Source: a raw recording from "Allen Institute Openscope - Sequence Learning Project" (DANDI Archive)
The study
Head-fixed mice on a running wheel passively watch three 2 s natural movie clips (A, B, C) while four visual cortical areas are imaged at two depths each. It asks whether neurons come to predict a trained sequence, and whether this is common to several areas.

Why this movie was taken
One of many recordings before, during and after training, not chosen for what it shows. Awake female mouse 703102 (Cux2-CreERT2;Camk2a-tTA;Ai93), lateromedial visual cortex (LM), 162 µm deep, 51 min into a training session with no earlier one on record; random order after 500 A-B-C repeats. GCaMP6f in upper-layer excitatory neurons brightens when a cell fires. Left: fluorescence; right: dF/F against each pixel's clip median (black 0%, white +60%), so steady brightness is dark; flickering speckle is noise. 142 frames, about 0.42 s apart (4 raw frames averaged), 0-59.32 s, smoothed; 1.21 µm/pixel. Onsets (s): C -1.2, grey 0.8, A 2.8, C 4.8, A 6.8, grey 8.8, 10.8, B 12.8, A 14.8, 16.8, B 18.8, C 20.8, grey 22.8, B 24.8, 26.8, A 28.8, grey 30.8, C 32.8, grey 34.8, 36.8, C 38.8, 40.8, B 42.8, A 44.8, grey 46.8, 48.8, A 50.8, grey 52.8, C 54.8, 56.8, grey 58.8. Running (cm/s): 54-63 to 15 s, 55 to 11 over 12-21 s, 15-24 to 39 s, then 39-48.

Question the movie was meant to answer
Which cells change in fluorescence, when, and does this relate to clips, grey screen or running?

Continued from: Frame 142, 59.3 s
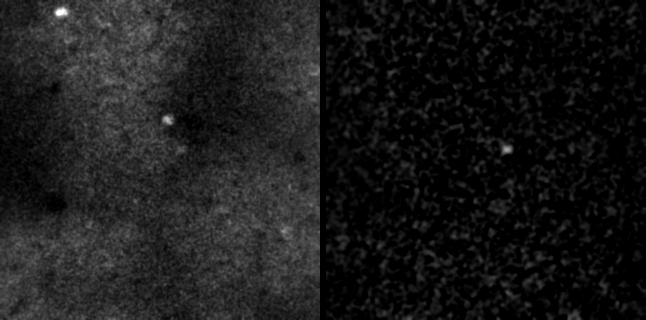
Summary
Upper-layer excitatory neurons in LM combine input from primary visual cortex, local partners and feedback. Here only a few fire at any moment, each for about a second, so GCaMP6f shows clips as relays of cells over mostly quiet tissue.

A recruits a lower-left pair near onset, then a right-of-centre soma 0.6-1.1 s in, in all seven showings. B opens with a lower-right soma, passes to an upper-edge cell at about 1.4 s, then a triangular lower cell around its end, in all five. C opens with central ring-like, bottom-edge and upper-left somata, then an upper soma at about 1.2 s in all eight showings and, in most, a lower central one.

Grey leaves the field nearly silent, except for brief cells just after some clips end and an upper-edge soma that often rises late in it. Neuropil follows content too: it rises 2-3% at most clip onsets, stays up about a second in B, and dips below its grey level later in A and C. The change is proportional in bright and shadowed tissue, so stray light is unlikely.

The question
The movie answers this largely for clips. Cells keep their positions, so identity can be matched. Activity patterns at matched delays correlate 0.38-0.55 between showings of the same clip, about 0.03 between different clips and 0.09 between greys. The first showings fit as well: the cells active at 0.0 s reappear at 5.5-6.3 s. In a later recording of the same mouse and area, at rest, same-clip correlations are lower (0.20-0.35) but still far above different clips (0.02-0.03), so running is not required.

Grey is almost empty during both slow (32.0 s) and fast running (48.4 s), so speed alone does not drive most cells, though it may scale some responses.

The triangular cell fired around B's end before A, C, B, A and A. Late-B content or B's offset explains this; an expectation of C after every B is not excluded. The soma active before C at 38.3 s is not a C-onset cell and did not repeat. Nothing clearly shows sequence prediction. Each clip appears only five to eight times.

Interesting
1. Running may reweight C's cells in both directions. An upper-edge neighbour reached 41-122% in six fast-running Cs but 4-13% in two slow ones, and the ring-like onset cell 33-59% against 12-13%. A lower-right cell did the reverse (at most 36% against 57-71%), while the upper soma stayed near the display's ceiling. Other work finds cells raised and lowered by running in every visual area studied, LM included (PMC8967903). Confidence is low: two slow showings, close in time. Many showings across speeds would test this.

2. A's onset pair was strong when A followed grey or A (36-138% at 3, 17 and 51 s) and weaker after B or C (5-38%, four showings), with no overlap for either cell. The upper-right onset cell needed grey (55-60% against 3-19%). Contrast change or recent activity could set this gain; the trained C-to-A order gave no boost. Confidence is moderate to low. Varying the preceding clip over many trials would test it.

3. The steadily bright upper-edge soma rises late in several greys (2.5, 12.6, 37.4, 50.1 and 54.3 s), peaks before the next clip and fades as it plays. It did not rise in the two short greys during slow running. Visual drive may suppress it, with state helping to release it. Confidence is moderate. Longer greys at different speeds and targeted electrical recording would test this.

